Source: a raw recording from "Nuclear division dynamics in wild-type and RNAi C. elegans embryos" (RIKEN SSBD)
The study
A collection of 3D time-lapse DIC recordings of early C. elegans embryos, either wild type or with one gene silenced by RNAi, made to measure nuclear division dynamics.

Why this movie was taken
It is one of several wild-type (N2) recordings in the collection, which also holds RNAi embryos; it was not selected for what it shows and may be uneventful. No RNAi or other treatment is stated. Imaging is label-free DIC, so there is no fluorescent marker and grey levels reflect optical contrast only. The six panels (three across, two down) are six focal planes of the same embryo, 3.5 µm apart, in reading order, so a nucleus can pass from one panel to the next; the same object in neighbouring panels should not be counted twice. Scale 0.158 µm per pixel. There are 179 frames, 40 s apart, from 0 to 118.7 min; time zero is the start of recording, and time since fertilisation is not recorded. Anterior is not marked. Each frame was shrunk and divided by its median brightness, so overall brightness changes over time are not meaningful. 21 frames are missing from this copy and are black; these are gaps, not events.

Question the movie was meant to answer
When and where do nuclei divide in an untreated wild-type embryo during the recording, and how are they arranged in three dimensions over time?

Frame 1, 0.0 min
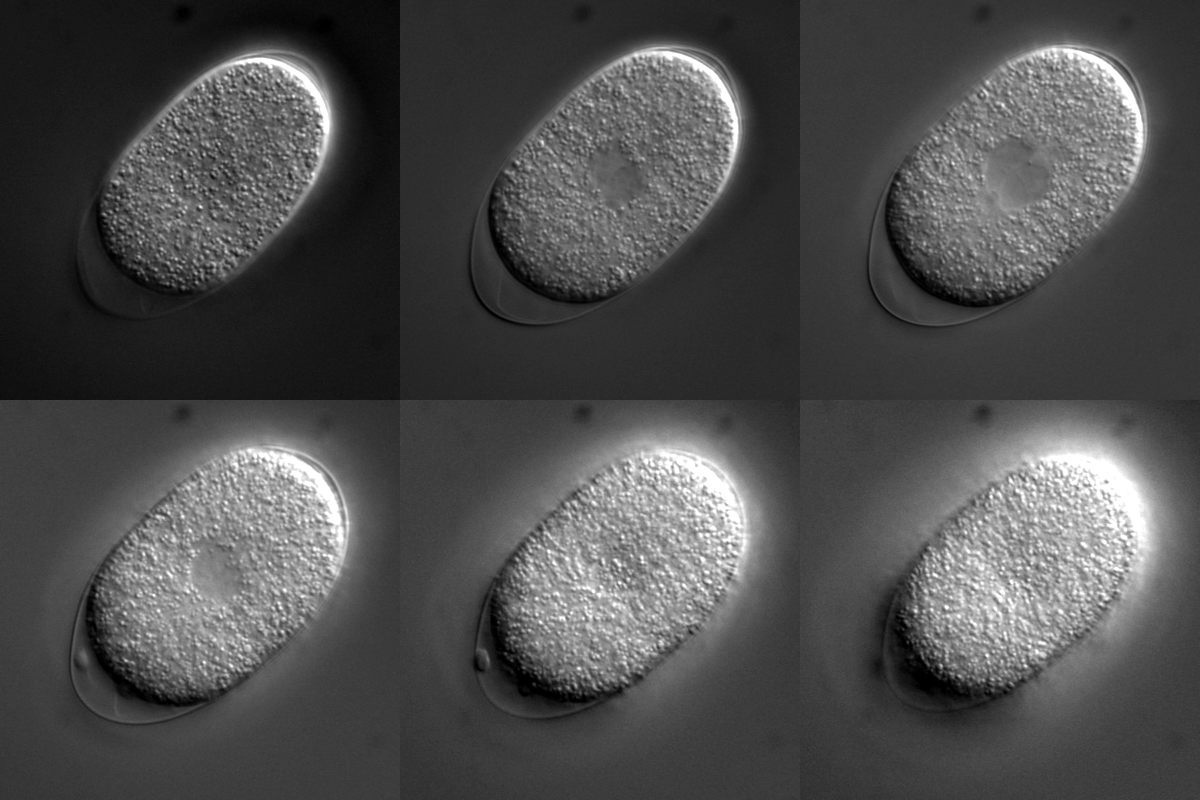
This is a one-cell *C. elegans* embryo, a zygote inside its eggshell, and it appears to be preparing for first mitosis. Yolk granules and other organelles fill the cytoplasm and scatter contrast in DIC, whereas nuclei and spindle regions exclude them and look smooth. A single smooth area lies near the cell centre, largest in the third plane and still present in the planes on either side, so it is one structure several micrometres deep. Its edge is irregular, with no crisp nuclear outline, so I read it as the joined sperm and egg pronuclei, centred and probably near nuclear envelope breakdown; an early spindle seen obliquely is possible. No furrow indents the cortex.

A small body in the gap between cell and eggshell, at the end with the wider space, is probably a polar body. Polar bodies usually mark the anterior, so that end is provisionally anterior.

In other wild-type embryos, PAR proteins polarise the zygote and cortical forces pull the spindle posteriorly, giving a larger AB and a smaller P1; AB then divides before P1. With no treatment stated, this recording should supply the normal baseline: when each nucleus divides, along which axis, and where its daughters settle in depth.

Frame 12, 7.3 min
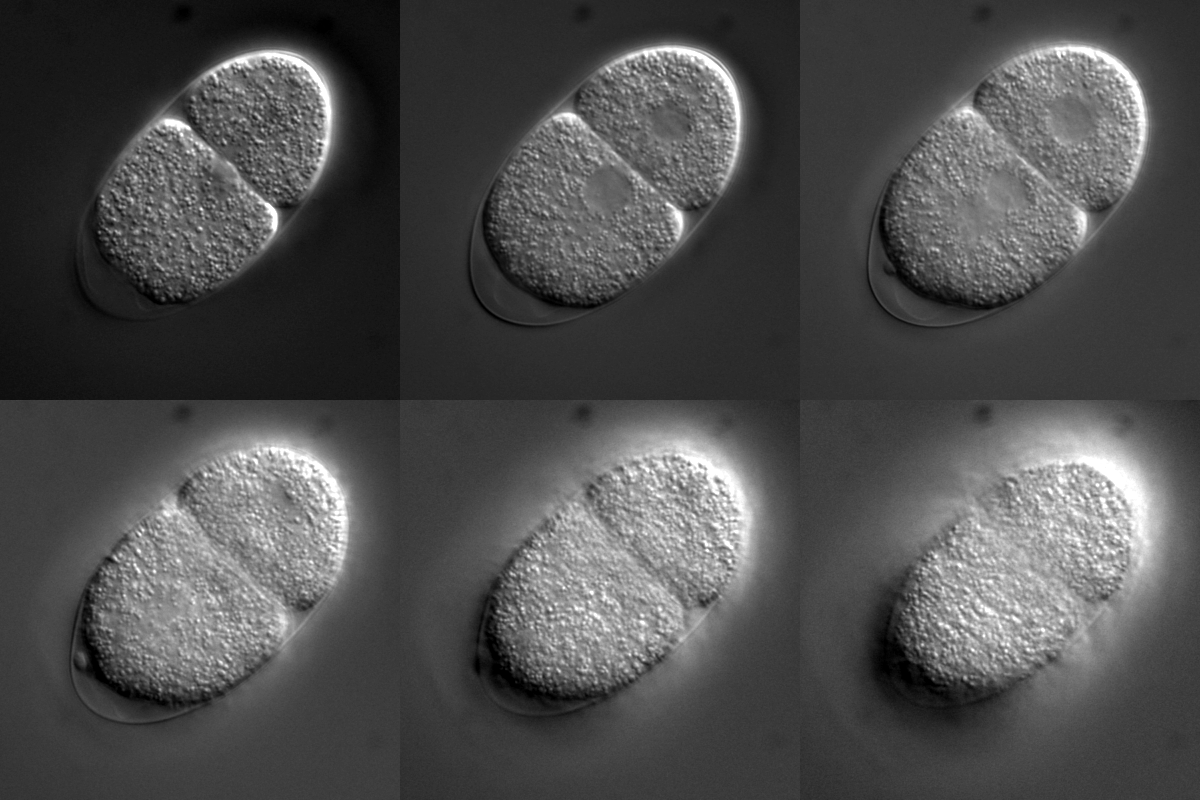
The zygote has completed its first mitosis and cytokinesis, producing two unequal daughters with re-formed nuclei. By 1.3 min the central clearing had shrunk and lost its shape, supporting nuclear envelope breakdown around the start. At 3.3 min a furrow already notches both flanks in most planes. At 4.0 min the boundary spans the deepest plane but only notches the sides of the first. The actomyosin ring thus closes off-centre, and the boundary crosses all planes by 5.3 min, about two minutes after the furrow is first seen.

The larger cell lies at the polar-body end, so I now read it as AB, the smaller as P1, and that end as anterior. The unequal cut fits a posteriorly displaced spindle, although its displacement was not captured.

Small nuclei flank the new boundary from 5.3 min and are larger and rounder at 7.3 min, probably because they import protein and chromatin decondenses. Both are clearest in the second and third planes. AB's stays close to the boundary while P1's moves toward the middle of its cell. The smooth zone behind AB's nucleus is probably a centrosome-aster region.

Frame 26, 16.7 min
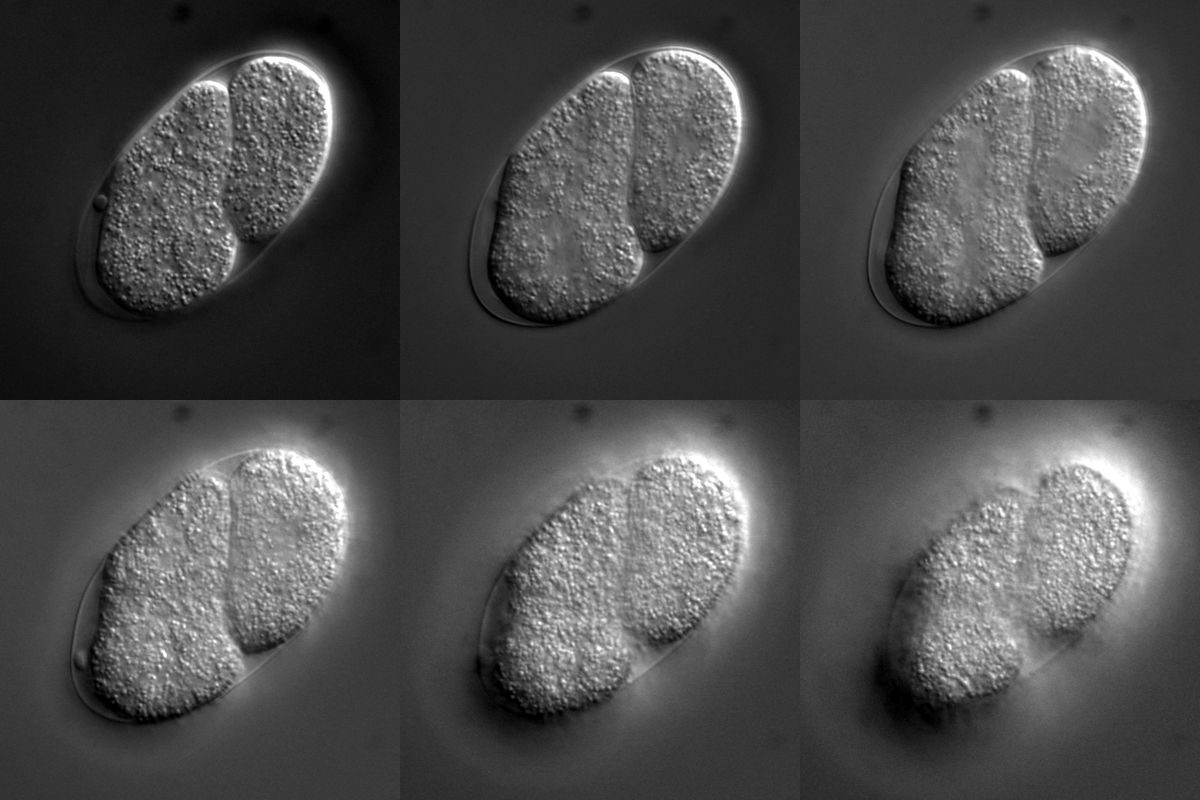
AB has entered mitosis ahead of P1 and is in late anaphase, starting cytokinesis. Its nucleus first left the new boundary and centred by 10.7 min, moving into the smooth zone noted earlier; microtubules from its centrosomes probably did this. AB's nuclear outline is gone at 15.3 min, whereas P1's nucleus is still intact. By 16.7 min P1 has lost its outline too, leaving an oblong clearing, probably a spindle lying roughly along the long axis. P1 thus trails AB by roughly one to three minutes. In other embryos, the lag reflects P1's smaller size and PAR-dependent slower checkpoint and Cdk1 activation.

Between 15.3 and 16.7 min AB elongates sharply, with smooth zones near both ends, and indents in the deepest planes. The eggshell leaves too little room across its width, so the elongating AB skews, sliding one end along P1 and tilting their boundary. That posterior end should become ABp, making its flank provisionally dorsal, and the other ABa.

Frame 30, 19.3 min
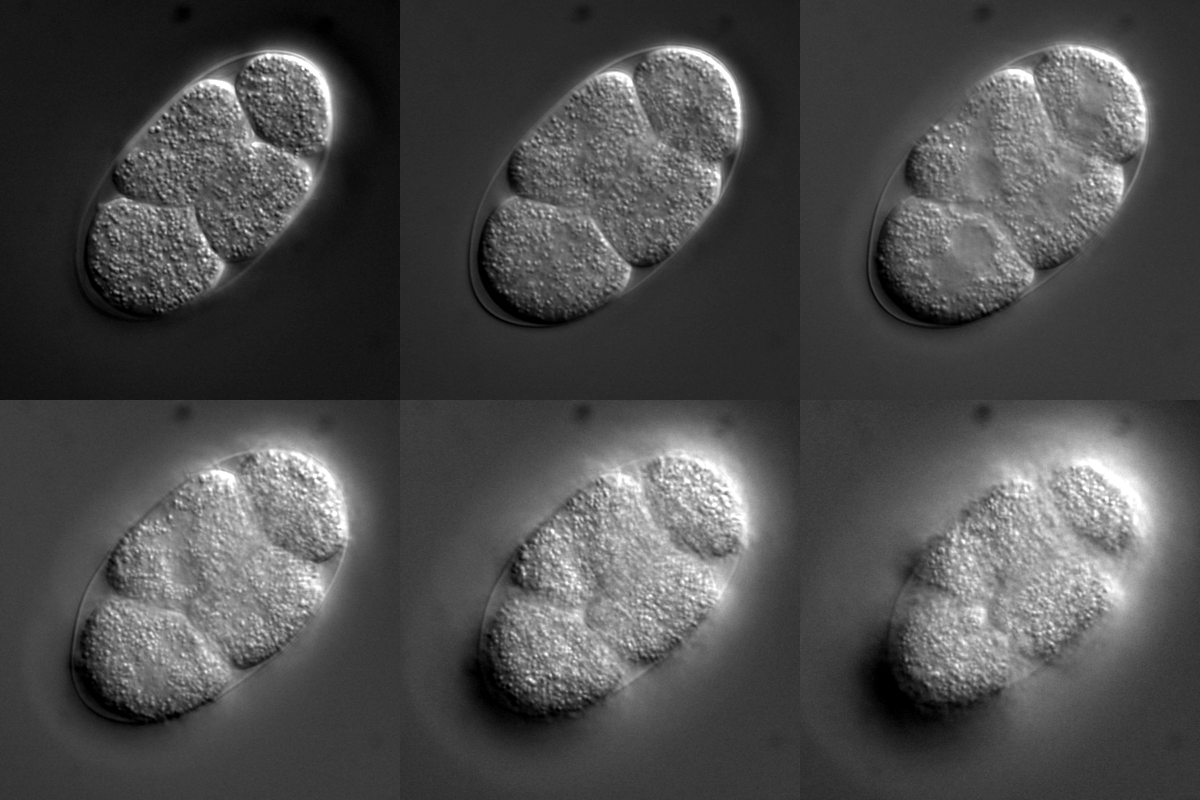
The embryo has gone from two cells to four, with P1 again trailing AB, by about 1.3 min. AB's furrow is deep by 17.3 min and its boundary crosses the planes at 18.0 min, while P1 is still uncut with a stretched clear spindle region. P1 is cleaving at 18.7 min and its daughters are separate by 19.3 min, leaving a smaller cell, P2, at the posterior end and a larger EMS beside the ABs.

The cells settle into a rhombus: ABa anterior, P2 posterior, ABp and EMS on opposite flanks. This supports calling ABp's flank dorsal, and EMS's ventral. The ABp–EMS border is now hard to follow, probably because it tilts through depth. ABp touches P2; in other embryos, that contact lets P2's APX-1 activate GLP-1/Notch in ABp, making it differ from ABa.

ABa's nucleus has visibly re-formed in the third plane, and P2 has a clear area there, probably a nucleus re-forming.

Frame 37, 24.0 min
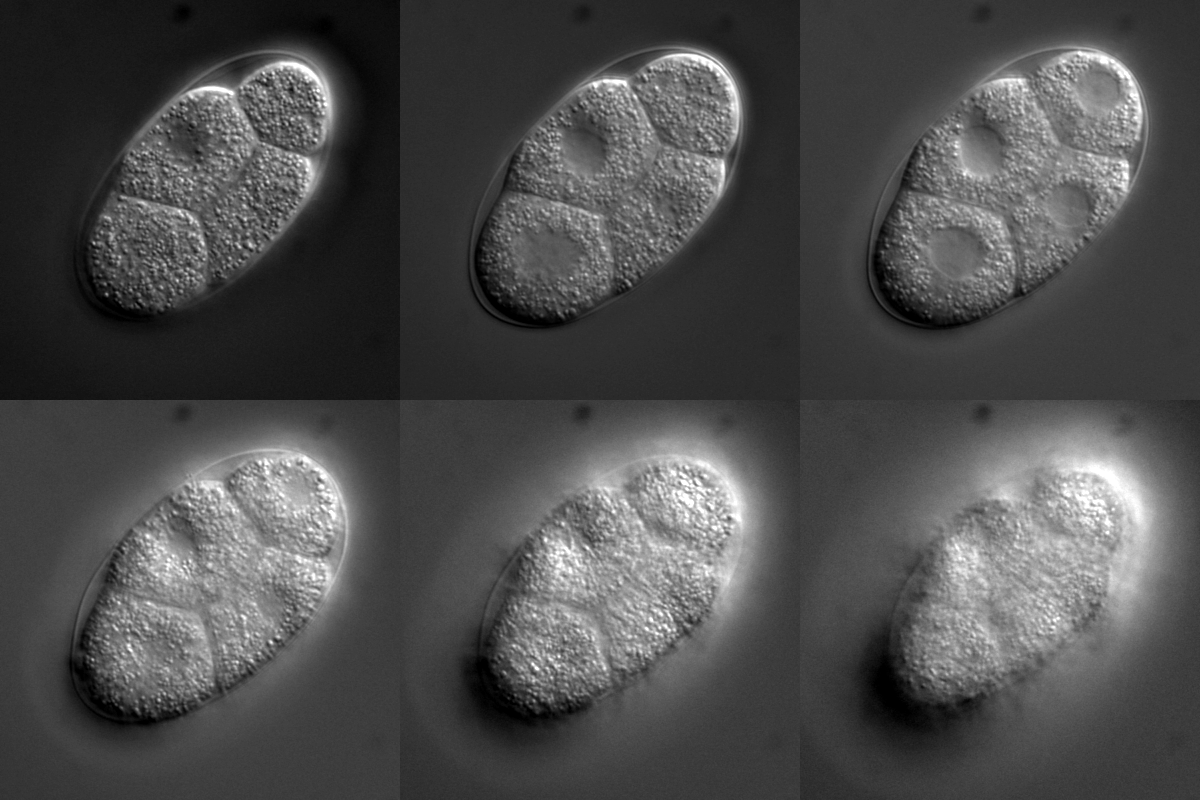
The four cells are in interphase, rebuilding nuclei and probably replicating DNA; in other embryos these early cycles run from S to M without real gap phases. ABa's nucleus is already round by 20.7 min, and all four have distinct nuclei by 22.7 min. At 24.0 min the ABa and ABp nuclei look larger than those of EMS and P2, consistent with AB's earlier exit from mitosis and its larger daughters.

ABp's nucleus first appears in the third and fourth planes, near ABa. By 24.0 min it has centred along the cell and reaches into the first plane, while the other three are clearest in the third. Astral microtubules probably move it. EMS's nucleus sits toward P2, but no centrosome rotation is resolved.

The cells also relax from mitotic rounding: ABa's curved front flattens and the notch between ABa and EMS closes, probably as cortical tension drops and cadherin contacts spread. The ABp–EMS border, previously hard to follow, is now distinct.

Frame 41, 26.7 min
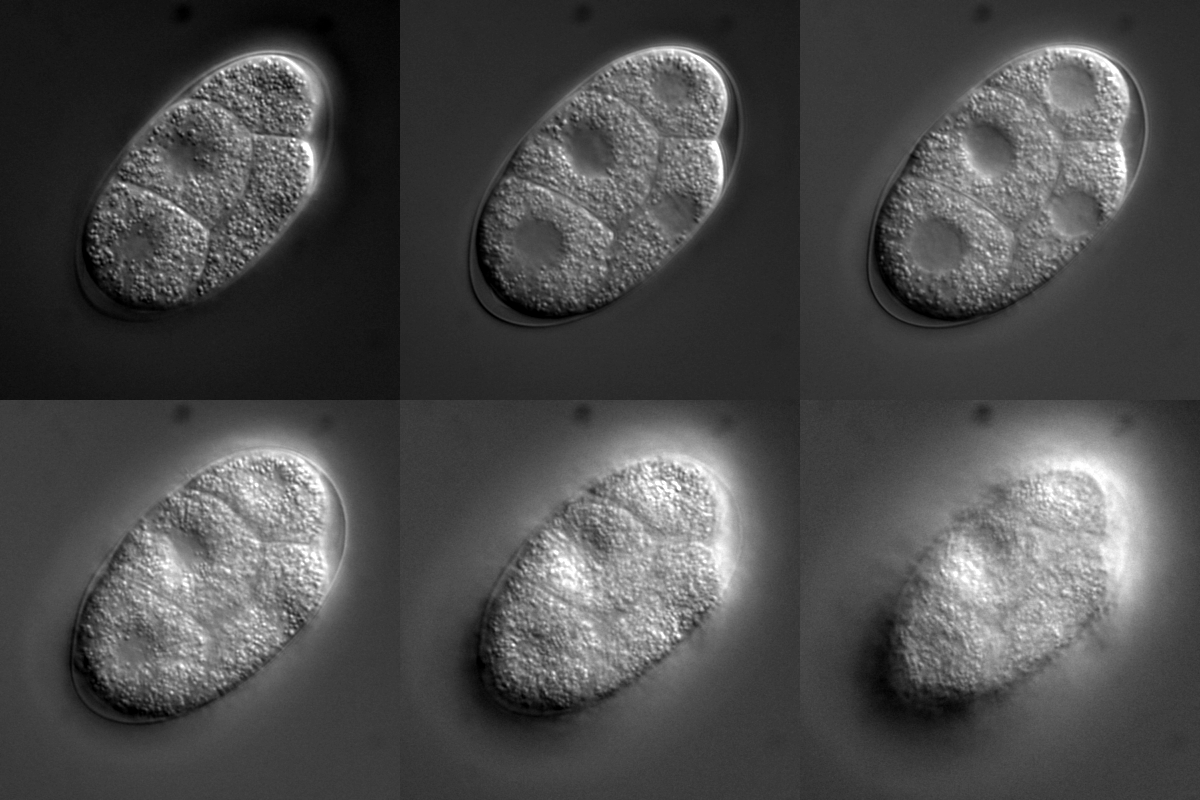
The four cells remain in interphase or perhaps early prophase, with all four nuclear outlines intact, but they are rearranging their contacts inside the eggshell. P2 shifts toward the dorsal flank and spreads against ABp: the outer notch between them shrinks by 24.7 min and is nearly gone by 25.3 min, while one opens between P2 and EMS on the ventral-posterior side. ABp bulges toward EMS, leaving EMS narrower beside it. Cortical tension, cadherin adhesion and confinement by the shell probably balance to drive this shift. P2 still touches both ABp and EMS; in other embryos, P2 sends Notch and Wnt signals to these neighbours, respectively.

EMS's nucleus lies close to its outer ventral surface. The ABa, EMS and P2 nuclei all reach shallower planes than before; because this shift is shared, slight rolling of the embryo or focus drift is as likely as active nuclear migration. The AB daughters' nuclei remain the largest, consistent with their cycle running ahead.

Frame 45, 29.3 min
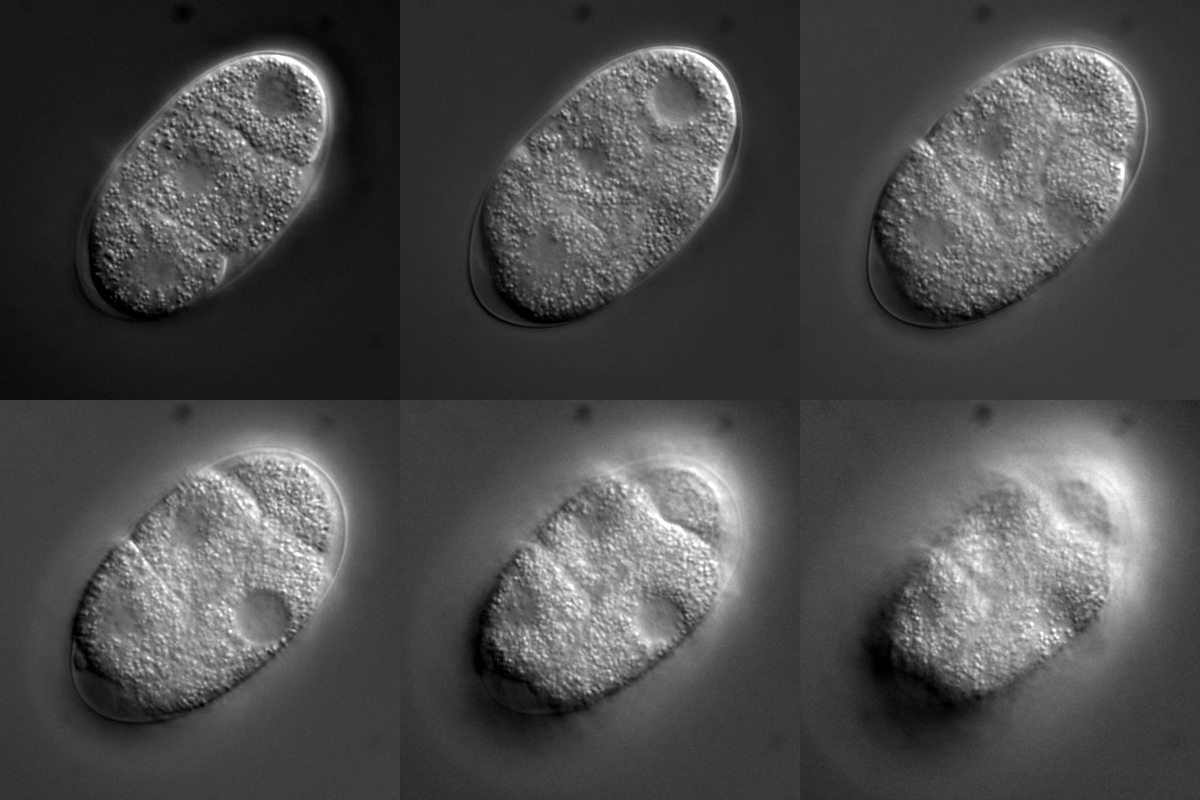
ABa and ABp have entered mitosis together, while EMS and P2 remain in the previous stage with intact nuclei. The AB nuclear outlines blur and their clear areas become irregular by 28.7 min, consistent with envelope breakdown around then. By 29.3 min each AB cell shows diffuse smooth patches in both the shallowest and the deeper planes, so their spindles probably lie largely through depth, which would be the left–right axis, and may be elongating in anaphase. No furrow is resolved yet.

Within the last 40 s the neighbours shift abruptly: EMS's nucleus sinks from the third plane to the fourth and fifth, while P2's rises into the first and second. Opposite movements rule out simple focus drift here. Elongating AB cells probably push their neighbours within the tight shell, though a roll of the embryo could contribute. In other embryos, chiral cortical flow skews these divisions and establishes left–right asymmetry; that skew is not resolved here.

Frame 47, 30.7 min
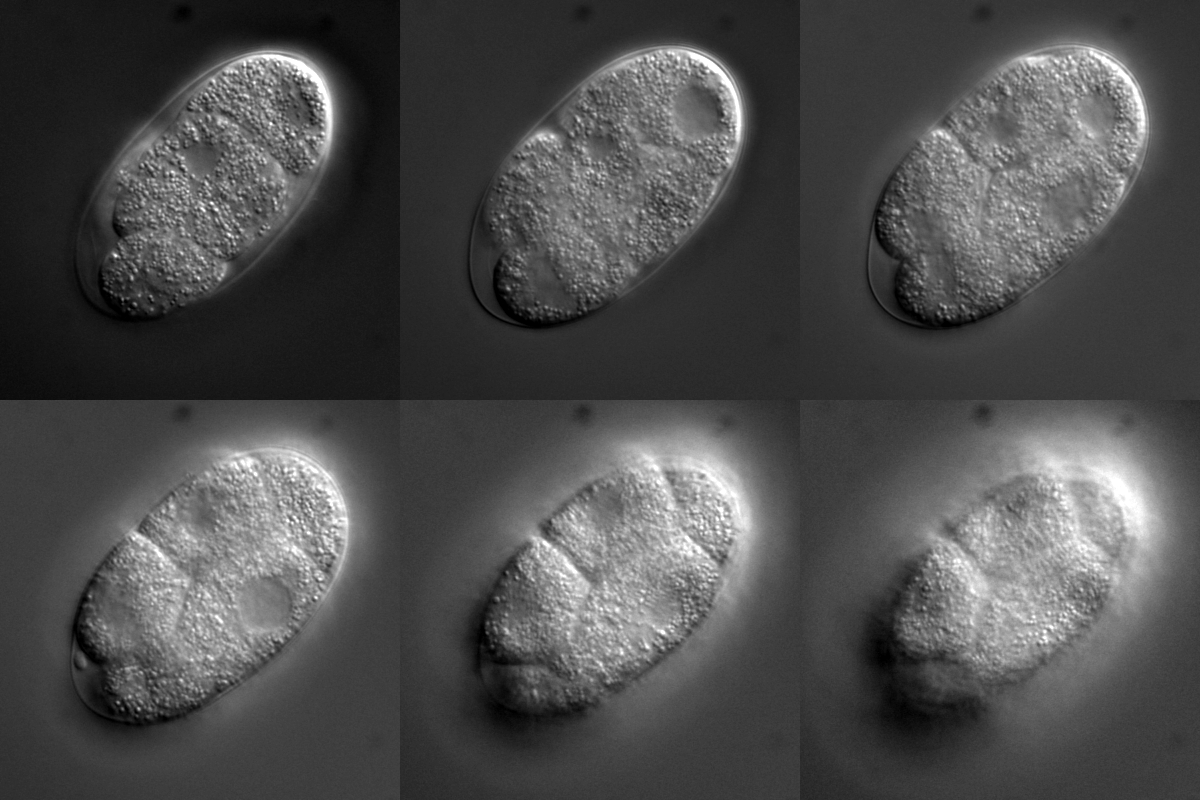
ABa and ABp have moved from anaphase into cytokinesis together, while EMS and P2 still have intact nuclei. ABa's furrow starts to notch the anterior end at 30.0 min and is deep in the second to fourth planes by 30.7 min, separating a shallow, more anterior daughter from a deeper, more posterior one. ABa therefore splits through depth but skewed along the long axis. In other embryos chiral actomyosin flows accompany AB-lineage cytokinesis and turn ABa's spindle by about 28° (PMC7394549), placing ABal ahead of ABar; by that rule the shallow daughter is ABal, making the first planes the embryo's left.

ABp's smooth zones run through most planes, fitting a spindle seen nearly end-on. Its cut probably lies close to the focal plane, so completion is not visible.

P2's nucleus sinks back from the first and second planes to the second and third, but EMS's stays centred near the fourth, about 5 µm deeper than before AB anaphase. The AB cells' elongation may thus have displaced P2 only briefly, whereas EMS keeps its new place as furrowing redistributes the crowding.

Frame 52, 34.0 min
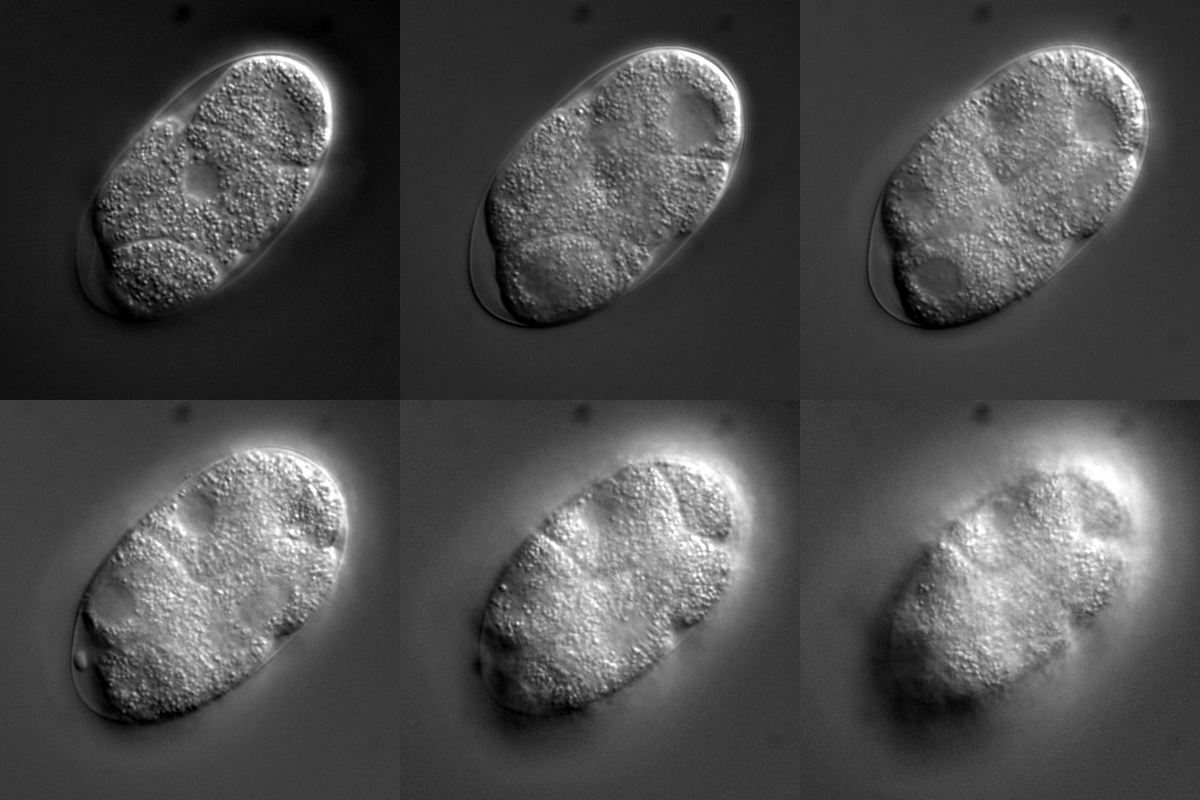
The AB lineage finishes its second round of division, the embryo's third, as EMS enters mitosis and begins to cleave, while P2 still waits. Four AB granddaughter nuclei are distinct by 34.0 min: ABal's in the third plane near the anterior end, ABar's in the fourth and more posterior, ABpl's in the first, and ABpr's dorsally in the third and fourth. ABp's two nuclei at separate depths support its left–right division, although its cut is still not seen directly. The ABal–ABar and ABa–ABp notches fill in, probably as cortices relax and adhesion spreads.

EMS's nuclear outline fades between 31.3 and 32.7 min, so its envelope breaks down a few minutes after AB's. At 34.0 min its ventral surface notches in the fourth and fifth planes, between smooth patches, probably a furrow separating anterior MS from posterior E. In other embryos, P2's Wnt and Src signals orient this spindle and specify E as gut precursor. P2's nucleus remains round and intact.

